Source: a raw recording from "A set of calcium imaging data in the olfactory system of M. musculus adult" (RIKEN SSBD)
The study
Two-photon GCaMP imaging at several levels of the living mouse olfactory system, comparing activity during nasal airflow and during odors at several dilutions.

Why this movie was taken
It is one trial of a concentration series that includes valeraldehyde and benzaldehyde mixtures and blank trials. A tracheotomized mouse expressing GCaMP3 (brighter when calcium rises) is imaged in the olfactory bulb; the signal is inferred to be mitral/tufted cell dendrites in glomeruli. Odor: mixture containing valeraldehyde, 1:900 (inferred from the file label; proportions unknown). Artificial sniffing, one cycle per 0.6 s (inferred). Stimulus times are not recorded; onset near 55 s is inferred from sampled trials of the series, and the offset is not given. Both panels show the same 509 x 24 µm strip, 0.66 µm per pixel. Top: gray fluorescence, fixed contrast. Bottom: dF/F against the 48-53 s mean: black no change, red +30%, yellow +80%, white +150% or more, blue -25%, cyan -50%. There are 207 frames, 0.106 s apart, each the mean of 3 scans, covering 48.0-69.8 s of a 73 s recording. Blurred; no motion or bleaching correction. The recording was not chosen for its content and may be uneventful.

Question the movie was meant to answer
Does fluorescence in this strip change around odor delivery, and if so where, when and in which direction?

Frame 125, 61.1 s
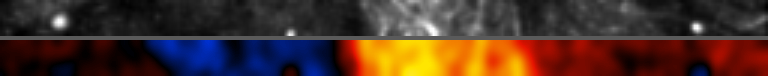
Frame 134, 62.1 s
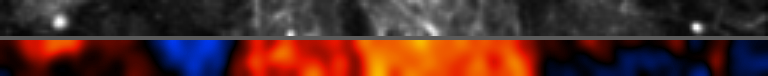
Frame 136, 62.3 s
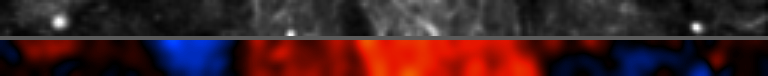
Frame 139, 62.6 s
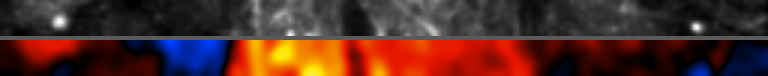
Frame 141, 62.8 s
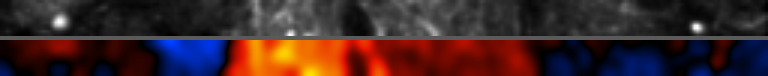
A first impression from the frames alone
The most strongly excited glomerulus sinks about 20% below baseline without a sniff ripple for over 10 s. Seen: after about 135-150% above baseline, calcium crosses baseline near 59 s, reaches 18-22% below and has not recovered by 69.8 s, with a sharp border. Per the notes its ripple falls from about 4% to under 0.5%, while the process patch keeps its own. Inference: airflow-driven activity in this tuft has stopped and outlasts the probable odor offset by several seconds. Exhausted or blocked sensory axons, an afterhyperpolarization or lasting inhibition could do this. Simple bleaching or movement would not selectively abolish the rhythm.

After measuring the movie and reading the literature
Smell leaves one glomerulus deaf to airflow
After a strong response to a smell, one input module of a mouse's olfactory bulb dropped below its resting signal and lost the sniff rhythm for many seconds in four of four odor trials and not in the one blank, while two of its four neighbours never did so.

What cannot be tested comes first. No sensory axons, glutamate, airflow stop or stimulus clock are in these files, and all five movies are one mouse and one strip. The cause is inferred.

A glomerulus gathers input from sensory neurons sharing one receptor. Before odor all five patches flicker at 1.67 Hz, the artificial sniff. This is probably airflow-driven, as bulb rhythm under imposed nasal airflow is known to be.

The observation is real. Glomerulus B rises to +281%, crosses below baseline near 59 s and stays low to the last frame. The low is about 19% on the supplied scale and 42% in the gray panel. Its ripple falls about tenfold to noise, in a test that recovers an added 2% ripple; 12 of 16 sub-regions agree. The nearby bead is steady.

It repeats: B falls silent in 4 of 4 odor movies and C in 4 of 4; A and D in none; E briefly in one; no glomerulus in the single blank. With 1:300 benzaldehyde mixture B's ripple and mean return from about 67 s, and C recovers at 1:2700. So 'over 10 s' holds for B here, but is not universal.

Silence starts about two seconds before the probable odor end (61.4 s, inferred from the 1:2700 plateau). With benzaldehyde mixture, more odor gave less excitation but longer silence in B and C (2 of 2 pairs), and D is strongly excited without silence. C's second burst at 62-66 s fits input returning through its working range as odor clears. I favour silenced sensory input (about 55%), then bulbar inhibition (about 25%).

Several measurements go against that. At 1:2700 silence follows a full plateau, so block is not needed. In B the weakest dose was still silent at the end, and three of four B durations are cut off. Shorter excitation leaves more time for silence in a fixed window. Concentration fell with trial number. D and E respond in the blank, so the 55 s event is not odor alone.

Averaging, blur or baseline choice cannot remove a rhythm from selected patches, though offset handling changes the depth and the excerpt hides recovery.

The nearest opened paper, PMC8059884, already describes adaptation, reduced inhalation coherence at high concentration and below-baseline glutamate. What may be new is the airflow rhythm staying absent for seconds after odor in 2 of 5 glomeruli; the likely source paper, unavailable here, may plot these trials. To decide: image axons or glutamate in B during the low, and stop airflow.

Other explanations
(a) Inhibition within the bulb (periglomerular, granule or presynaptic): about 25%. For: glomerulus-specific lows after excitation. Against: B stays silent whether C is silent or firing again and whether D is high or back at baseline. Unseen neighbours and long-lasting inhibition cannot be excluded.
(b) Afterhyperpolarization from the output cells' own firing: about 10%. For: silence always follows excitation; at 1:2700 B has both the largest integral (12.7) and silence to the end. Against: D has integrals up to 20.3 without silence, and the benzaldehyde pairs run the other way (2 of 2).
(c) Calcium below GCaMP3's useful range hiding a surviving ripple: about 6% as sole cause. For: B's depth at 63-66 s is similar in all 4 odor movies (-0.36 to -0.46), as at a floor. It would still mean low calcium.
(d) Bleaching, movement, focus or display: under 2%. Bead beside B steady; ripple and mean recover together in Bz 1:300 from about 67 s.
(e) Airflow stopped: under 1%; process patch and D keep the rhythm.

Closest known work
Nearest opened: PMC8059884 (Moran et al. 2021, passages). Glutamate onto M/T dendrites adapts more and loses inhalation coherence at higher concentration; suppressive M/T calcium signals were nearly always accompanied by glutamate suppression, attributed to possible OSN adaptation (citing Lecoq et al. 2009), receptor inhibition or loss of external tufted drive. Same: adaptation, weaker inhalation coupling, below-baseline signals. Left as possibly new: loss of the airflow rhythm persisting seconds after the probable odor end, in 2 of 5 glomeruli of one strip.
Lecoq et al. 2009: cited there; not found by search, not opened.
PMC3027679 (passages): rat bulb rhythm depends on nasal airflow; ORN mechanosensitivity proposed. No post-odor loss in passages read.
PMC7378796 (passages): sniff-locking without odor in OSNs and M/T cells. No post-odor loss in passages read.
PMC7335155 (passages): OSN antagonism for mixtures; different phenomenon.
PMC6175855 (passages): light-driven mitral signals return to baseline shortly after stimulus.
PMC5890244: first sniff only. PMC5517565 and PMC10904487: search words absent. PMC3610170: not informative.

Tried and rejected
Checked and rejected: repeated frames, saturation; bead drift; off-frequency noise; insensitivity of the ripple measure, by adding known ripples. Could the processing make it? Frames average 3 scans, giving 9.45 samples/s for a 1.67 Hz ripple, and the same averaging shows the ripple before odor and elsewhere. A fixed 48-53 s baseline and a 4 um blur cannot remove a rhythm from one patch. The unsubtracted offset and unknown gray black level do change the size of the low (19% or 42%). Excerpting at 69.8 s hides recovery.
Withdrawn: my earlier claim that silence in B lengthens with concentration; 3 of 4 durations are cut off. Rejected: strong excitation always leaves silence (D, 0 of 4). E's low here is not counted: its ripple is reduced (14.1 to 8.4%) but present and the right bead dims. The 'blank' is not featureless: D and E rise to +86% and about +100%, so an airflow or valve step or residual odor occurs at about 55 s. In Val 1:2700 A, D and E rise before 55 s. Papers were read as passages, not whole; one search was refused.

